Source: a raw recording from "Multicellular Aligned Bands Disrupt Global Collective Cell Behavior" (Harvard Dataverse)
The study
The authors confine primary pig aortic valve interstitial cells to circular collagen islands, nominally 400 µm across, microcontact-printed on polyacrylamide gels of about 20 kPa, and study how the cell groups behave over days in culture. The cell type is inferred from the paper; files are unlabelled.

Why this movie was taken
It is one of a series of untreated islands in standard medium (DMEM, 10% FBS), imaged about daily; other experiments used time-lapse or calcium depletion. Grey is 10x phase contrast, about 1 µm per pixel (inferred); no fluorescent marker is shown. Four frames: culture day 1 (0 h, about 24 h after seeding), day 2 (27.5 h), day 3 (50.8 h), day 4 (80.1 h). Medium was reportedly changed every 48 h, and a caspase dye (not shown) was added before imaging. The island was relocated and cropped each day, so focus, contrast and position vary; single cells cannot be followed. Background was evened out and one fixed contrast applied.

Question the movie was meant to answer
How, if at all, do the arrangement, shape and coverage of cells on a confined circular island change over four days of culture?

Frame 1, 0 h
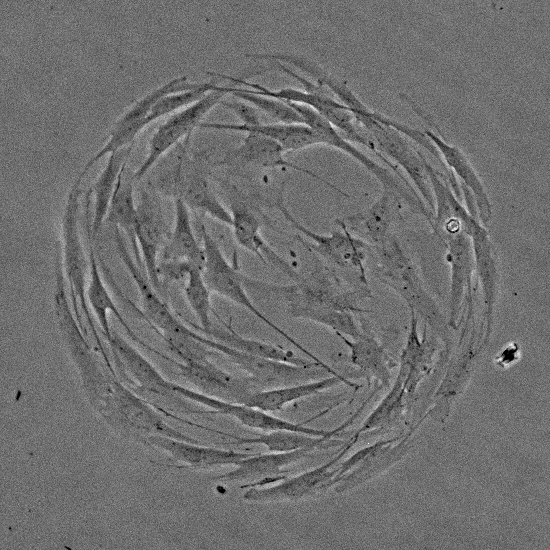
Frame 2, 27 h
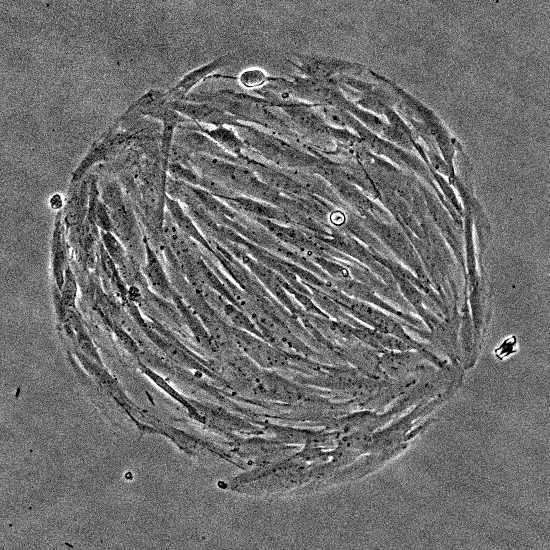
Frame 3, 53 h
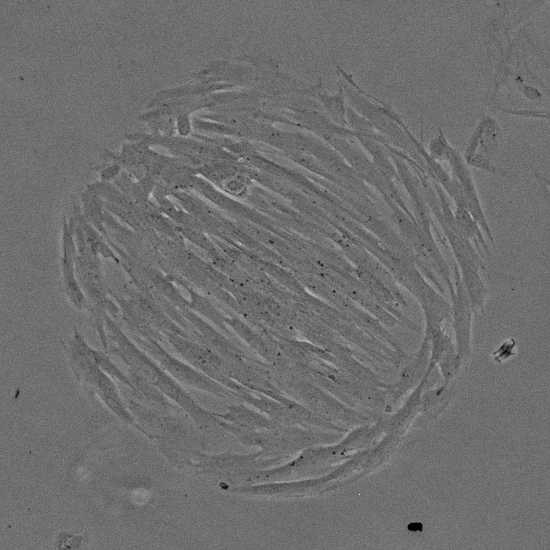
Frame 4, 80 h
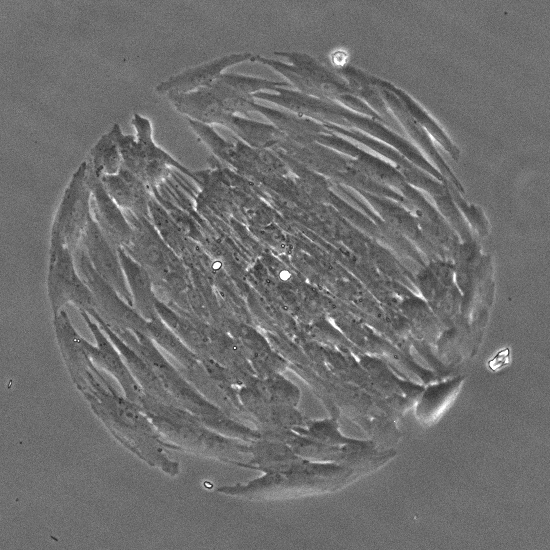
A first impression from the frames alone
The notch is shaped like a file of spindles that let go at one end and recoiled, not like a general rim retreat. Frames: by 80 h the sheet has an inlet about 50 µm wide and 90 µm deep. Its sides are smooth, nearly straight and parallel to the spindles, and its floor is blunt against the dense centre. Cells on both lips still reach close to the printed circle. Inference: the inlet is about one spindle long and a few spindles wide, so a small file of cells may have lost its rim anchorage and shortened inward while the cells beside it held. That is a more specific event than tension tearing a sheet. The alternative is a split between lateral neighbours under tension across the axis, which would make a tapering slit rather than a blunt inlet. Local cell death is also possible.

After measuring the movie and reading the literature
Cell sheet opens near its alignment pole
By the fourth day one crowded disc of valve cells had opened a blunt, bare inlet near one end of its shared alignment axis; loss of rim grip under tension is the likeliest cause, but nothing here measured force, death or the printed collagen, and the cells were not seen to recoil.

The tests that would settle the cause could not be run: there is no time-lapse, force map, death channel or collagen image. What is seen is one inlet, in one island, on the last of four visits.

It reaches 83-89 um in from the upper-left rim and is about 38-52 um wide between dark cell edges, or 17-32 um between halos. Its footprint held cells on the first three visits and falls below all 32 rotated controls only on day 4, so it opened between 50.8 and 80.1 h. It lies 11 deg from the alignment axis. The tips of its lips still reach the printed circle, though the left lip is jagged and has a second notch. Each frame is a single background-evened image, so processing cannot have made it.

The proposed mechanism, a file of spindles releasing at one end and recoiling, is not shown, and one test went against it. Flanking cells, measured without the inlet's edges, ran at 25 deg on day 3 (18-31) and 47 deg on day 4 (35-62), so the inlet is unlikely to be the vacated track of day-3 spindles. The day-3 footprint alone is too noisy to decide (10-58). The blunt shape recurs in none of three other islands, and no shortened cell was identified.

A wider reading, that an aligned contractile sheet loses its grip near the ends of its axis, fares better. Seven of nine rim features marked by eye in three islands lie within 25 deg of the axis, against 28% by chance; a fourth island is too blurred. The marks were not blind and are not independent. Thin strands beside the inlet look stretched, and a flap near the other pole looks raised. Against it, two of nine features are off-pole, the main island's equator was more open than its poles on days 1-3, and island 23's failing side was already open on day 1 before filling in. A weak rim or patchy collagen is therefore a live rival, as is splitting between neighbours, visible elsewhere in the same sheet.

I put tension-driven loss of anchorage at about 55%, the strict one-file version at 12% within that. The nearest paper opened reports aligned fibroblast sheets that detach from edges and contract most along their axis; only the local inlet on a disc is left as new. The source paper could not be opened. From memory, unverified, it ties detachment to traction at band endpoints, which would leave little new. Interest is low.

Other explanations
(a) Lateral split between neighbouring spindles that widened, about 20%. For: lens-shaped openings across day 4, V-shaped notches in island 18-2, slight taper. Against: blunt floor, near-parallel sides. May co-occur with rim release.
(b) Weak or lost collagen, gel damage, or disturbance at medium change, about 15%, raised after the check. For: island 23 open on the same side on day 1; off-pole gaps; handling between visits; collagen not imaged. Against: this footprint was covered on three visits.
(c) Local death, about 10%. For: rounded cells nearby on days 2-3, bright round bodies on day 4. Against: almost no debris in the inlet. Caspase channel not supplied, so untested.
(d) Imaging or processing artefact as the origin of the opening: effectively excluded; see tried_and_rejected.

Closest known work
Nearest paper opened: PMC13274700 (passages read). Dense aligned 3T3 sheets on PDMS detach from their edges, spontaneously or when disturbed, and contract more along the alignment axis than across it. Same: edge release and axial contraction. Differs: whole sheets, cut or peeled, other cells. Left as new: only a local inlet near the pole of a confined disc, seen in one island.
PMC8478414 (passages read): embryonic fibroblasts on circular patterns; on soft substrates the monolayer retracts to the centre. Same: disc retracting from the rim. Differs: general retraction, radial alignment.
PMC10334361 (source; could not be opened): recalled as reporting detachment linked to traction at band endpoints; if so, little is new.
PMC13469578 (abstract only): model of interior holes at nematic defects, epithelial. PMC11525174 (abstract only): rupture of stretched epithelia.

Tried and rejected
Artefact check: each frame is one raw image (no projection or averaging), divided by its smoothed background and cropped. That cannot make a sharp-lipped inlet, and rotated controls share the same processing. Halo and day-4 contrast do affect width. Daily sampling hides the process and could make a gradual retreat look like one event.
Failed measures: coarse texture segmentation closed over the inlet; the finer one found it (positive control). Automatic pole-versus-equator open fraction agrees for island 23 day 3 (0.245 vs 0.002) and main day 4 (0.057 vs 0.013), but reads zero in island 18-2 day 4 despite visible notches, because halo fills them, and fails on blurred island 12-1 day 4. It is noisy on early frames too: in island 12-1 it marks thin cover as open, so its day-1 values there (pole 0.182, equator 0.359) and possibly island 23's day-1 value are uncertain.
Template matching failed for 2 of 5 marks on day 4 (reversed contrast); positions were read by eye and checked by rigid fit.
Withdrawn: "no openings before day 3 in any island", contradicted by island 23 day 1; the 49 deg local axis, contaminated by inlet edges.
Not testable: recoil, cell length change, death, tension.

